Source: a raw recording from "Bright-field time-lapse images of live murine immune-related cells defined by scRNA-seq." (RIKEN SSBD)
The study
The depositors filmed single live mouse cells in bright field, then isolated each one with an automated cell picker and profiled it by single-cell RNA sequencing, which gave the cell its type. One set covers three cell lines (T cell, leukemia, hematopoietic progenitor); the other covers primary blood CD4+ T, CD8+ T and B cells.

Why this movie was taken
It is one recording of many in a collection pairing the images of a live cell with its sequencing-defined type; it was not chosen for any event. It shows one cell assigned to the T cell line, from the three-line set, probably imaged as a mixture (inferred from the file name). Greyscale transmitted light, Nikon Ti2-E, 20x objective, one focal plane; no fluorescent marker, so brightness is optical contrast and depends on focus. 30 frames, 1 min apart, 0 to 29 min. The field is a 32 x 32 µm crop, enlarged 4x to 0.08 µm per pixel, so fine detail is interpolated; contrast is fixed. The crop appears re-centred on the cell in each frame, so travel across the dish cannot be read. No treatment is recorded; medium, temperature and substrate are unknown.

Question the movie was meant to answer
What do the outline, size and internal texture of this one cell look like over 29 min, and do they change?

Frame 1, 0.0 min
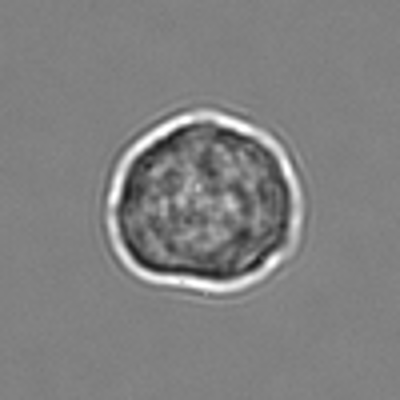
This is a single mouse cell that sequencing assigned to the T cell line, alive and apparently intact at the start of 29 minutes of filming. It measures roughly 14 µm across, whereas resting mouse T cells from blood are typically about 6-8 µm, so it fits a growing, proliferating line. In such lymphoid cells, a large nucleus usually fills most of the volume, with a thin shell of cytoplasm holding mitochondria, vesicles and ribosomes. Under the membrane, an actomyosin cortex sets the tension: even tension rounds the cell, while local contraction, actin assembly or loosening flattens it, ruffles it or raises blebs.

The cell is now compact but not quite round. Its border has blunt corners, a shallow dent along one side and a small notch nearby, so cortical tension or membrane support is probably uneven there. It has no long protrusion or trailing tail, and therefore no clear migratory polarity. The sharp, unbroken edge and mottled interior argue against lysis, though they do not prove health. That mottling mixes chromatin, organelles and out-of-focus structure, and I cannot trace a nuclear boundary. With no stimulus recorded, the movie tests how much outline, size and texture vary in one cell of known identity.

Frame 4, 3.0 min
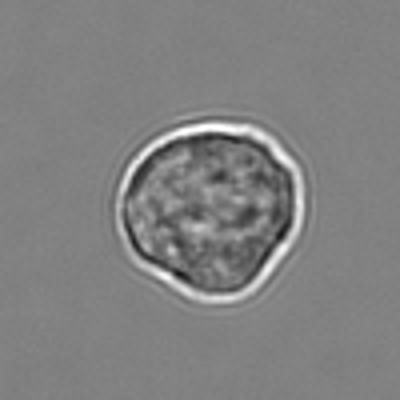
The cell is remodelling its cortex from minute to minute while staying intact. Its dented outline first becomes smoother and rounder over one to two minutes, with only a small notch and then a flattened stretch left. By 3 min, one side has become a broad, blunt lobe between two straight to slightly hollow flanks. Stronger actomyosin tension along the flanks, pushing cytoplasm into a softer region between them, would probably produce this shape at this speed. The lobe holds mottled material like the rest of the cell, so it does not look like a fresh, clear bleb, which usually starts without organelles. A slow actin-driven bulge is also possible.

I cannot follow any single granule, and most of the pattern changes each minute through organelle movement, focus change or rolling of a loosely attached cell. As the lobe appears, however, the coarse pattern of the cell's core partly keeps its place. That modestly favours real reshaping over a roll that brings an existing lobe into profile. The width remains near 14 µm, so I see no clear swelling or shrinkage, and one lobe does not establish migratory polarity.

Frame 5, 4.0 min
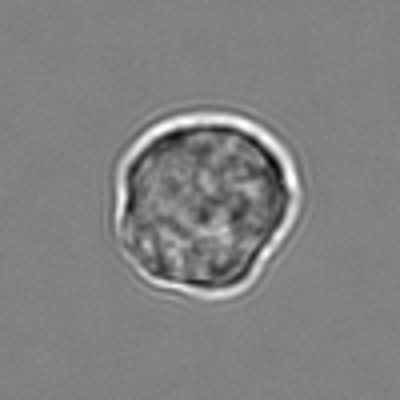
The cell is redistributing its cortical deformation: the flank on one side of the blunt lobe has pushed outward within a minute, while the flank on the other side remains straight to slightly hollow. The new shoulder merges with the old lobe into a wider bulge, with a shallow dip between them and a fresh dent just beyond. The opposite border has become rounder. A local loss of cortical tension, with contraction at the dent driving cytoplasm outward, would probably do this. Actin assembly is an alternative, since the shoulder's edge is fainter than elsewhere and could be thin, although defocus could look the same.

The shoulder contains mottled, partly streaked material, so again it does not resemble a fresh, clear bleb. The persisting hollow flank argues against simple in-plane rotation, but rolling out of plane remains possible. The cell's overall size is about the same, which fits reshaping without obvious volume change, and no stable front or tail has formed.

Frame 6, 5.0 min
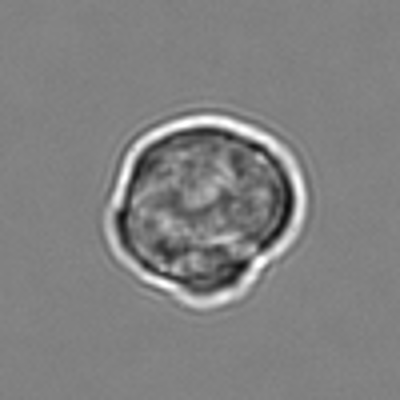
The cell is concentrating its bulge into a smaller lobe with a pinched base, as cortical deformation shifts around the perimeter again. The flank that had stayed hollow has mostly filled out into a rounded shoulder, leaving a sharp notch where it meets the lobe; a shallower bend marks the lobe's other side. Actomyosin contraction at these bends, with cytoplasm pushing out softer cortex between them, would probably do this. The bright streak across the lobe's base could be a fold or contracted band there, but also an out-of-focus edge.

The shoulder that appeared a minute ago persists, and its edge is now as distinct as the rest, so its earlier faintness was probably focus or tilt and gives little support for a thin actin sheet. The filled flank also removes my argument against in-plane rotation, although the lobe has stayed on the same side. The cell looks slightly broader, but focus could account for that. The border remains unbroken, with no sign of lysis.

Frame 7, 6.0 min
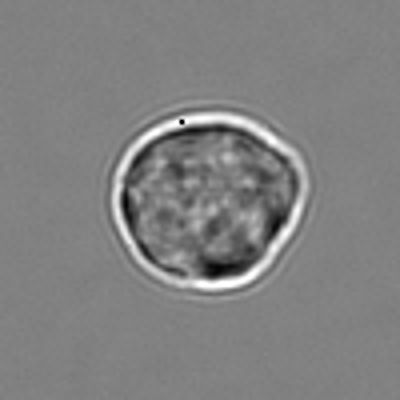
The cell has lost its pinched lobe within a minute and returned to a smoother, rounder shape. A low, rounded border now stands where the lobe projected, and the sharp notch beside it has opened into a nearly straight flank. The likeliest cause is retraction: actin and myosin rebuild under the bulged membrane, pull it in and even out the tension. In other cells, blebs often retract over about a minute or two, so the speed fits, although this lobe lasted longer and contained mottled material. Rolling could also have carried it out of profile.

Deformation has not ended, because the neighbouring shoulder now narrows to a blunt corner between two flattened stretches. Dark bands beneath the former lobe and along the straight flank could reflect folded membrane or a thicker edge, but also focus. The streak at the lobe's base is gone, so it was not a lasting structure. The profile is slightly smaller, mainly because the lobe is missing, which is no evidence of volume loss.

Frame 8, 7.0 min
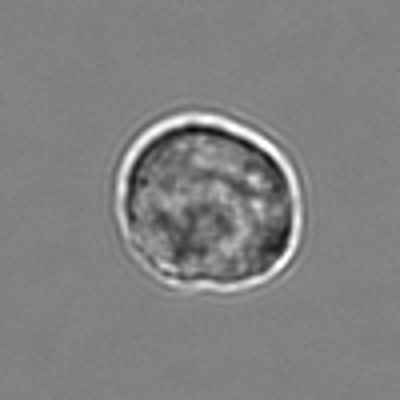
The cell is rounding up further, as its cortex evens out the last corner left by the earlier bulges. The blunt shoulder has drawn in and the straight flank beside it has filled out, so together they now form one smooth curve. The profile is narrower across the former shoulder but hardly changed at right angles to it. This fits actomyosin pulling the shoulder in while cytoplasm moves into the neighbouring flank, without clear volume loss; rolling could produce the same change.

The cortex is still uneven: a shallow new dent marks the border near the retracted lobe, perhaps a spot of local contraction or slack membrane. The border next to it is fainter, with a short bright streak just inside. A fold or a thin, lifted edge is possible, but an earlier faint edge proved transient, so focus or tilt is as likely.

A curved dark band now crosses the interior. It might follow part of the nuclear surface, but one frame cannot show that.

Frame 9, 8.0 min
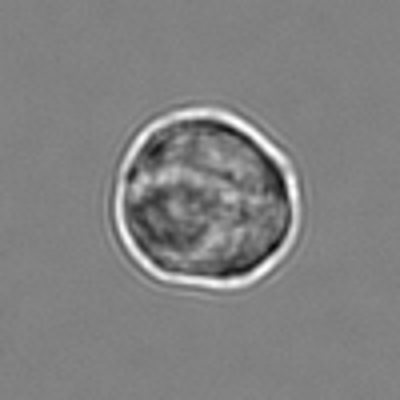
The cell has stopped rounding and is becoming faceted again, so the smoothing over the past two minutes was a pause in cortical remodelling rather than a settled resting shape. The small dent has opened into a nearly straight stretch between two blunt corners. Nearly opposite, a gently curved flank has straightened and now ends in a new corner. Tension is probably rising along these stretches, with the cortex bending where it is softer; slight rolling could also bring flatter faces into profile. The width stays near 14 µm, and no new lobe has formed.

The faint border is distinct again and its bright streak has gone, which favours focus or tilt over a lasting fold. Inside, only a thinner, shorter piece of the curved dark band remains in a similar place. Below it, a pale arc partly encloses a darker, rounded region, perhaps the nucleus, but its outline is incomplete and the surrounding texture has changed again.

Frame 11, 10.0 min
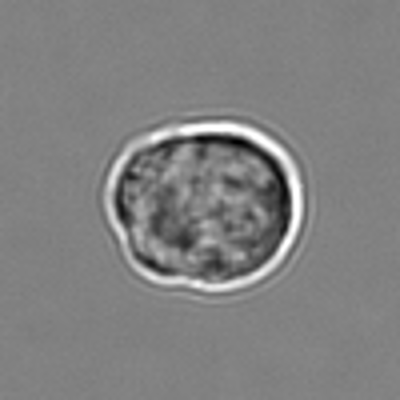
The cell is elongating slightly while its cortical activity gathers on one side. Over two minutes its profile goes steadily from nearly equal in both directions to about 16 by 13.5 µm, with the area almost unchanged, so cytoplasm is probably being redistributed rather than volume gained. The flattened flanks on the opposite side have relaxed into a broad smooth arc.

On the active side, a straight stretch and corner at 9 min fill into a rounded shoulder by 10 min. Next to it, two notches now bracket a low, mottled lobe, probably because the cortex contracts at the notches and yields between them. The notches lie close together rather than opposite each other, so they do not suggest a division furrow. Between 9 and 10 min the coarse pattern of the core stays roughly in place, so rolling is unlikely to explain the whole change.

A small bright granule and a pale patch lie just inside the active corner at 9 min, perhaps vesicles or a lipid droplet, but they are not distinct a minute later. The pale arc and dark rounded region are gone, weakening my guess that they outlined the nucleus. A dark streak stays near the earlier band's position, but its length changes, so its identity remains uncertain.

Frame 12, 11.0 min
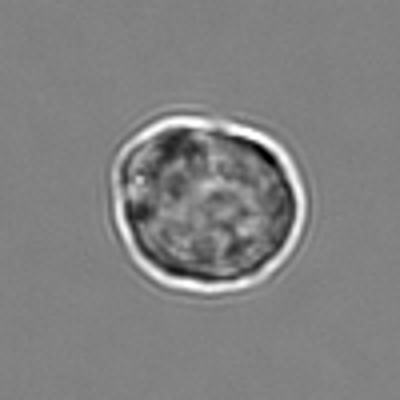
The cell is evening out the lobe and its two bracketing notches within a minute, while a new low bulge rises on the neighbouring flank. The notched side is now one nearly smooth arc, so the cortex there has probably released its local contraction and let cytoplasm refill the dents. The notches' disappearance also weighs against a division furrow, which would be expected to deepen.

The new bulge ends at a shallow dent where the border is faint and a pale streak runs inward, much like the short-lived dent at 7 min. Local contraction or a small fold could produce both, but so could tilt or focus. The profile is slightly rounder, about 15.5 by 14 µm, so the elongation has not continued; rolling remains possible.

Dark patches now lie beneath the bulge and along the adjoining border. Between them is a small bright granule, perhaps a vesicle or lipid droplet, close to where one lay at 9 min. It could be the same structure coming back into focus, but it was not distinct at 10 min and the surrounding texture has rearranged, so I cannot prove it.

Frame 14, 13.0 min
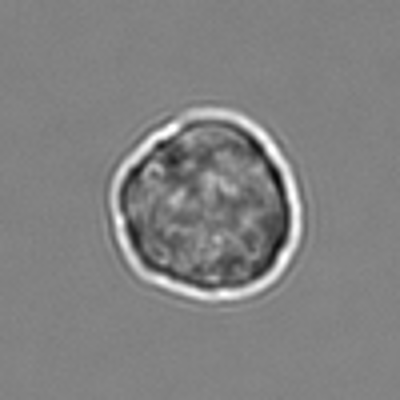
The cell is shifting its cortical deformation onto the neighbouring stretch of membrane: the spot that was dented at 11 min now lies on a broad dome, while the low bulge beside it has flattened. The dent first fills out to a blunt corner by 12 min, with a dark arc beneath the old bulge. By 13 min the corner has broadened and the bulge has become a nearly straight flank, with a small notch where it meets the dome. Actomyosin contraction along the flank, pushing cytoplasm into relaxing cortex, would fit this order. A small turn may have contributed before 12 min, but over the next minute the internal pattern largely keeps its place while the outline changes, so the later step is more likely true reshaping than rotation or rolling.

The dent's reversal makes a lasting fold unlikely. The overall profile is now almost as tall as wide, about 15 µm each way but bluntly triangular, with no clear evidence of volume gain. The dome's outer strip looks fairly uniform, perhaps cytoplasm with few organelles as in a young bleb, though focus could smooth it. A small ring near the flank may be a vesicle, but I cannot link it confidently to the earlier bright granule.

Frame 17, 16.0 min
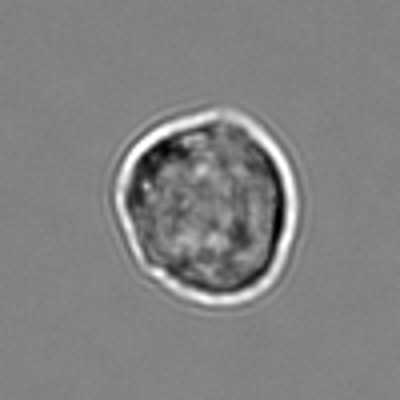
The cell has probably turned slightly in its plane while its cortical deformation continues. Between 13 and 14 min the internal pattern fits best after a turn of about 25-30°, and a similar notch lies farther round the border in the same sense, as if carried there. The outline as a whole does not follow, so the interior may have turned partly on its own while the cortex reshaped. By 15 min the flank that was straight at 13 min is a rounded shoulder and no notch is left, probably as contraction there relaxes and cytoplasm returns. A blunt lobe also stands out on the opposite side at 15 min, between two slightly hollow flanks, but a smooth arc replaces it a minute later, when the end beside the shoulder has narrowed to a blunt corner. Such quick reversals fit local tension rising and falling, or some rolling.

The dome's uniform strip is replaced by dark, then mottled material, so it gives little support for a lasting organelle-free bleb. Two bright granules lie under the refilled shoulder at 15 min. One remains in nearly the same place at 16 min, beside dark patches much like those at 11 min. They may mark a vesicle-rich region on that side, and the granule's persistence argues against extensive rolling over that minute. The profile, now about 14.5 by 16 µm, shows no clear volume change.

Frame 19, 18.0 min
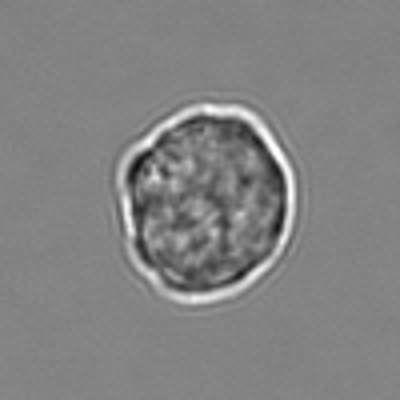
The cell is breaking up its cortical deformation into several small undulations instead of one main lobe. By 17 min the blunt corner has spread into a broad, smooth arc, while the flank across from the bright granule has dipped slightly. A minute later that dip is gone, and shallow dents separate low swellings along the arc and the side with the bright granule. Patchy actomyosin tension, pulling in at several spots and letting cytoplasm bulge between them, would probably do this; slack membrane wrinkling is an alternative. The dents are too shallow and scattered to suggest division.

A bright granule or cluster stays beneath the same shoulder in all three frames, strengthening the case for a vesicle-rich region held there and against extensive rolling. However, the dark patches around it shrink to a thin rim by 18 min, so they may partly reflect focus or thickness. Pale arcs now run just inside one border, possibly a fold or part of the nuclear edge. At about 14 by 16 µm, the profile shows no clear volume change.

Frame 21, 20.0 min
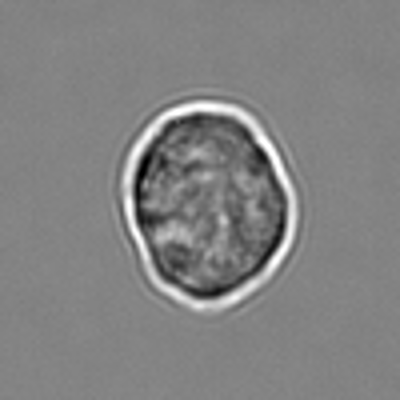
The cell first evens out its small undulations, then deforms again on a larger scale. By 19 min the shallow dents and swellings have merged into a nearly smooth oval, so the patchy cortical tension, or the membrane wrinkling, was short-lived. A minute later one flank is slightly hollow, the flank diagonally across is straighter, and one end narrows to a blunt point while the other stays broadly domed. Actomyosin contraction along the two flanks, displacing cytoplasm lengthwise, would probably do this. The profile lengthens from 16 to about 16.5-17 µm while its width stays near 14 µm. The border keeps the same thickness, so defocus is an unlikely cause, and the core pattern largely keeps its place, which argues against rolling. The projected area rises by only about 4%, too little to infer swelling. One minute of taper does not establish migratory polarity.

A bright granule still lies against the same shoulder at 19 min but is not distinct at 20 min, weakening the case for a fixed vesicle-rich region. The pale arcs also fade, so they were probably not a stable nuclear edge. A new dark streak enters where the hollow flank begins, perhaps a fold.

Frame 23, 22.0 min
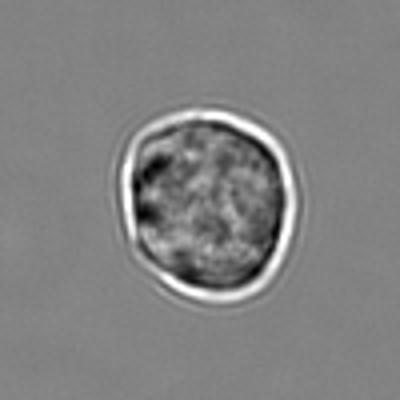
The cell is shortening back toward a rounder shape, so the taper at 20 min was another brief deformation, not the start of polarity. Its length falls from nearly 17 to 15.5 µm while its width stays near 14 µm. Cytoplasm has probably flowed back as the flanks relaxed. The projected area drops only about 5%, too little in one plane to infer volume loss.

At 21 min the hollow flank has filled into a low bulge with a faint border, meeting a sharp notch just where the dark streak entered. The pointed end has become a blunt lobe beside a new dent. Local contraction and yielding cortex would explain both, and the streak and notch could be one small infolding. By 22 min the notch is gone and the lobe has merged into a broad curve, leaving a flattened side between two blunt corners. A turn of about 20° in the plane would also bring much of the outline into register over that last minute, but the interior supports it only weakly.

Dark patches with a bright spot between them now lie under that side, one near the former notch. Their return modestly revives the idea of a vesicle-rich region, but folds, thickness or rolling remain possible.

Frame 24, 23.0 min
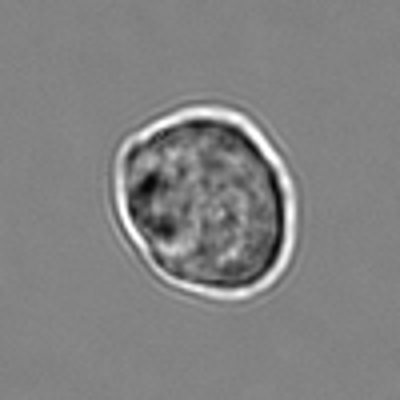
The cell is turning in its plane by roughly 20°, and this carries much of its deformed outline round with it. The border and the internal pattern both fit the previous minute best after a turn of about that size, in the same sense. The two dark patches with paler material between them travel with it by about 1 µm, so they behave as real structures fixed within the cell, perhaps an organelle cluster. A weakly attached cell could be turned by fluid drift or by its own surface movements, and nothing here separates these.

The low, broad lobe now on the patch-bearing side is therefore probably in large part a blunt corner that has moved round from the end of the flattened side, rather than new membrane pushed out. Some true reshaping remains: a small notch marks one end of the lobe, a shallow hollow the other, and the profile is a little longer and narrower. Uneven cortical contraction could do this. Mottled material fills the lobe, so it does not resemble a fresh, organelle-free bleb, and the overall size shows no clear change.

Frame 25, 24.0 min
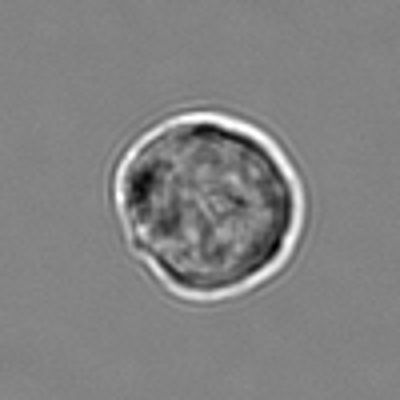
The cell is rounding up while its cortical deformation narrows to one small spot. The notch at one end of the low lobe has smoothed away, so the lobe now runs into a broad arc, and the straight flank across the cell has become more curved. At the lobe's other end, the shallow hollow has sharpened into a small step with a faint border and a bright spot just inside. Tension has probably evened out elsewhere while the cortex still pulls in or folds there. Similar faint-edged dents at 7, 11 and 21 min were short-lived, and focus or tilt could add to the effect. The profile is about 15 µm each way, with no clear volume change.

Both dark patches remain beneath the lobe, one broader and the other paler. Their survival through a third frame favours real structures, perhaps clustered organelles, and makes extensive rolling an unlikely cause of this rounding. The rest of the interior has again rearranged beyond tracing.

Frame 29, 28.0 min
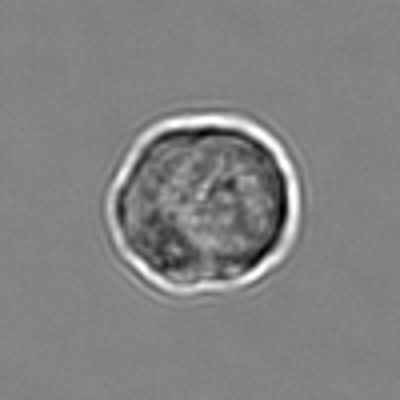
The cell keeps reshaping its cortex, and in the last minute it also turns as a whole. The step at the lobe's margin fills by 25 min, leaving a straight flank that becomes slightly hollow at 26 min. By 27 min the lobe is a blunt point set off by several dents. The internal pattern, including a central pale streak, stays recognisable in place from 26 to 27 min, so this sharpening is true deformation rather than rotation. Patchy contraction and yielding would explain the dents appearing.

The dark material stays under the lobe but changes form, from a dense rim at 25 min to a broad patch deeper in at 27 min. Between 27 and 28 min it shifts round toward the adjoining flank, while the central pale streak tilts and a dent moves along the border in the same sense. The whole interior fits a turn of about 40° in the plane, in the same sense as the turn between 22 and 23 min. The pattern survives it so well that rolling out of plane must be limited over this minute. The outline follows less exactly, and the lobe has blunted into a more faceted shape, so the cortex reshapes during the turn. At about 14.5 by 15.5 µm, the profile shows no clear volume change.

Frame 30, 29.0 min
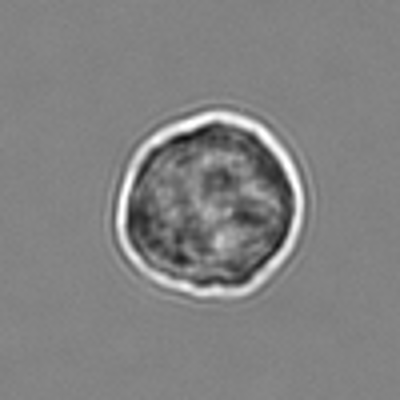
The cell ends the recording still reshaping its cortex, moving its deformation to a different part of the border within the last minute. The blunt corner near the dark material has rounded into a smooth arc. Away from it, a gently curved stretch has risen into a low peak between straighter flanks, and another corner has sharpened beside the small dent. Actomyosin tension probably relaxed at the first corner while rising along the new flanks.

The dent and the dark material stay on nearly the same sides, so the suspected in-plane turn has not clearly continued and does not explain these changes. The dark material is more dispersed and the central pale streak is gone, which could reflect organelle movement, slight rolling or focus.

At about 15 µm each way, the cell shows no clear net volume change over 29 min. Its outline and texture vary from minute to minute, but the border stays unbroken, and I saw no division, lysis or lasting migratory polarity.

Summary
This cell, assigned by sequencing to the T cell line, probably holds its shape through a balance between cortical actomyosin tension and the cytoplasm it encloses. Where the cortex tightens, the border flattens or dents; where it yields, cytoplasm can bulge out. In suspended fibroblasts, cortical myosin II forces do deform the rounded cell, though that work measured faster fluctuations [PMC4275901]. No molecule was labelled here, so the mechanism is inferred.

The cell changed shape throughout. A lobe formed at 3 min, widened at 4, pinched at its base at 5 and was gone by 6. The cell rounded at 7 min, became faceted at 8 and elongated slightly by 10. Bulges, dents and blunt corners then came and went on different sides from 11 to 18 min. It was nearly oval at 19 min, tapered at 20 and shorter again by 22. It also turned in its plane: by about 40° between 27 and 28 min, by about 20° between 22 and 23 min, and probably by about 25° the other way between 13 and 14 min, so some deformation was carried round rather than newly made. At other steps, notably 12-13, 19-20 and 26-27 min, the outline changed while the internal pattern largely stayed in place, which points to true reshaping. It ended faceted at 29 min. I saw no division, lysis or lasting migratory polarity.

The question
The movie answers the question partly. The outline is compact, closed and irregular, and it clearly changes: compare the dented border at 0 min, the smoother profile at 6, the blunt triangle at 13, the flattened side at 22 and the faceted shape at 29. The mean diameter stays at about 14.5-15 µm, with the longest profile, about 16.7 µm, at 20 min; measuring to the inner edge of the bright border would make all sizes 1.5-2 µm smaller. Projected area varies by about 10% with no net trend, but one plane cannot measure volume. The border's width hardly changes, so gross defocus does not explain the shape changes. The texture is always mottled. Its pattern is usually lost from one minute to the next but survives across some steps; turning, rolling, organelle movement and focus each probably contribute, and no nucleus is identifiable. In another cell of the same line, internal structures were easier to follow at the same frame rate, so the sampling interval alone does not explain the loss. That cell and a third one from this line also stayed compact and about 15-16 µm across while changing shape, one less and one more than this cell. Three cells cannot define the type.

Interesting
1. The cell deforms repeatedly without settling into a front and tail, and most deformations reverse within one to three minutes. A leukemia cell from the same collection kept a narrow tail throughout the sampled frames, so lasting polarity would have been visible. The cause could be spontaneous contractility in a poorly adherent cell. I am confident of the shape changes and that turning contributes at some steps, less so of the molecular cause. Volumetric imaging with labelled actin and myosin, with and without myosin inhibition, would test it.

2. Two dark patches stay under one side from 22 to 24 min and travel with the cell as it turns, and dark material remains near there until 29 min, again moving with the 40° turn. They could be clustered organelles, perhaps marking an internal polarity that the outline hides. Confidence is fairly high for real structures, low for their identity. Mitochondrial, Golgi and centrosome markers would test it.

3. Small dents with a faint border recur at 7, 11, 21 and 24 min and soon disappear. They could be transient membrane folds or local contractions; confidence is low because tilt or focus could mimic them. Faster focal stacks with a membrane dye would distinguish these.

